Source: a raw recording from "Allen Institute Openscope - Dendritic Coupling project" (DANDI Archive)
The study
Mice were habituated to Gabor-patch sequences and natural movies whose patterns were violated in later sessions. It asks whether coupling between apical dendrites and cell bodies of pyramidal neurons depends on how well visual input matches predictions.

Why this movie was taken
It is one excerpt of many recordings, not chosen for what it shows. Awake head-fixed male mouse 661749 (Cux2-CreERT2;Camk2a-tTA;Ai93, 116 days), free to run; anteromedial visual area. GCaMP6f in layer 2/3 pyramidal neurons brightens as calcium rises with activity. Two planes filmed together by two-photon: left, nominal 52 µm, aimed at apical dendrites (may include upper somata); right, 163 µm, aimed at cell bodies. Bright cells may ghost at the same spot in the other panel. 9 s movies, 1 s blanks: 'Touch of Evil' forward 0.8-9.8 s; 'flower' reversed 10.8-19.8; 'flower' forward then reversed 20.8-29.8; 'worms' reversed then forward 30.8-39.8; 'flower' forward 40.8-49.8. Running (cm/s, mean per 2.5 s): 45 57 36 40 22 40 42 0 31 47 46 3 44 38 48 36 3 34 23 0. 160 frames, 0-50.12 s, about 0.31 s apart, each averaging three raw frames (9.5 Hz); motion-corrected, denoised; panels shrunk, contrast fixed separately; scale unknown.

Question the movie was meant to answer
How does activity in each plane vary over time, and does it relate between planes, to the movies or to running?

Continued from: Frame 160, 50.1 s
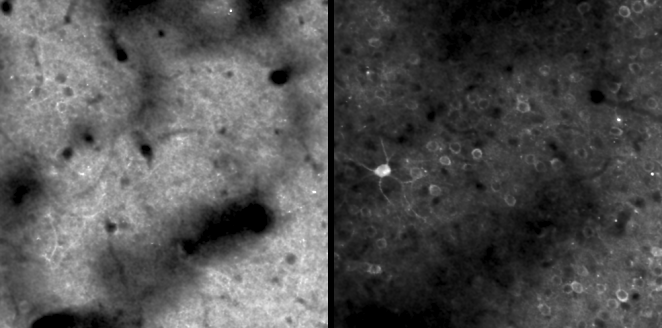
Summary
Layer 2/3 pyramidal neurons combine local and feedforward input near the soma with input to their apical tufts. Spikes and dendritic depolarisation admit calcium, which GCaMP6f reports. Here activity was sparse, brief and staggered. One superficial neuron fired in bouts at 2.2-4.4 s. Two others bordered the large vessel: one fired at 0 and 31.5 s, the other near 7.3 s as dozens of shallow sites lit up. Scattered shallow puncta rose and fell together from 11.3 to 12.6 s, and many sites lit again at 42.2-42.6 s. Deeper neurons formed small groups that partly recurred. A bundle of radiating branches and two nearby cells fired in similar order at 14.8-15.4 s and 27.7-28.4 s; the bundle also lit at 18.9 and 42.6 s. Another trio was active at 33.7-34.4 s and again within the staggered series of 37.8-39.4 s. Beads near the large vessel flared repeatedly, most clearly near 8.5, 25.2, 30.3, 41.6 and 46.0 s. Most transients cleared within a second or two, often earlier in thin branches than in somata. The neuropil stayed within about 3% of its usual brightness, and a lone deep soma was bright at 50.1 s.

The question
The movie answers partly. It shows clearly that each plane varies through brief events, mostly in few cells or processes, as at 14.8, 27.7 and 39.4 s, with occasional wider shallow events, as at 7.3 and 11.7 s. It shows no convincing coupling. Shallow bodies matching deep somata at 27.7 and 39.1 s are most likely ghosts, one appearing inside a vessel at 39.4 s. The numbers of active sites in the two planes rose together only weakly, and no more than chance once their shared background brightness was removed. One shallow spot followed both bursts of a deep neuron (34.0 and 39.7 s), a candidate only. No consistent film or running link appeared. The puncta followed one onset (10.8 s) and beads another (40.8 s), but other onsets brought nothing similar. Neither neuropil nor the number of active sites followed running: fast running (22.5-25 s) accompanied few events, and neurons fired while the mouse was stopped (18.3-18.9 s). Single presentations and coarse running averages cannot exclude weak effects. In other work, layer 5 tufts and somata of visual cortex were strongly coupled whatever the stimulus or running (PMC6974354), but those were traced cells.

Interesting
1. Small groups of deeper neurons were active together twice, at 15 and 28 s and at 34 and 39 s, more closely than expected if each cell's activity were shifted independently in time. Shared input or recurrent connections could explain this, as in ensembles known from visual cortex (PMC8376248). I am fairly confident that the cells recur, less that the grouping is not chance, because I chose the groups after seeing them. Longer recordings with many repeats of each film would test it.

2. Beads at the large vessel's broad end flared in at least seven bouts, including one that began about when a film ended and lasted through the blank (29.9-30.9 s). One axon or thin dendrite could be repeatedly active without needing the film. I am confident that the sites recur, but unsure what they are. Longer recordings in darkness, with tracing or a presynaptic marker, would help. The same approach would show whether the puncta of 11.3-12.6 s are boutons of one axon.

3. One deep neuron stayed bright with a filled nucleus and varied by only about 5%, much like the neuropil around it. It may overexpress the indicator or have high resting calcium; nucleus-filled GCaMP neurons elsewhere respond weakly or abnormally (PMC9699699). I am fairly confident it is atypical, but not why. A calcium-insensitive red marker, lifetime imaging with a suitable sensor, and repeat sessions would separate these causes.

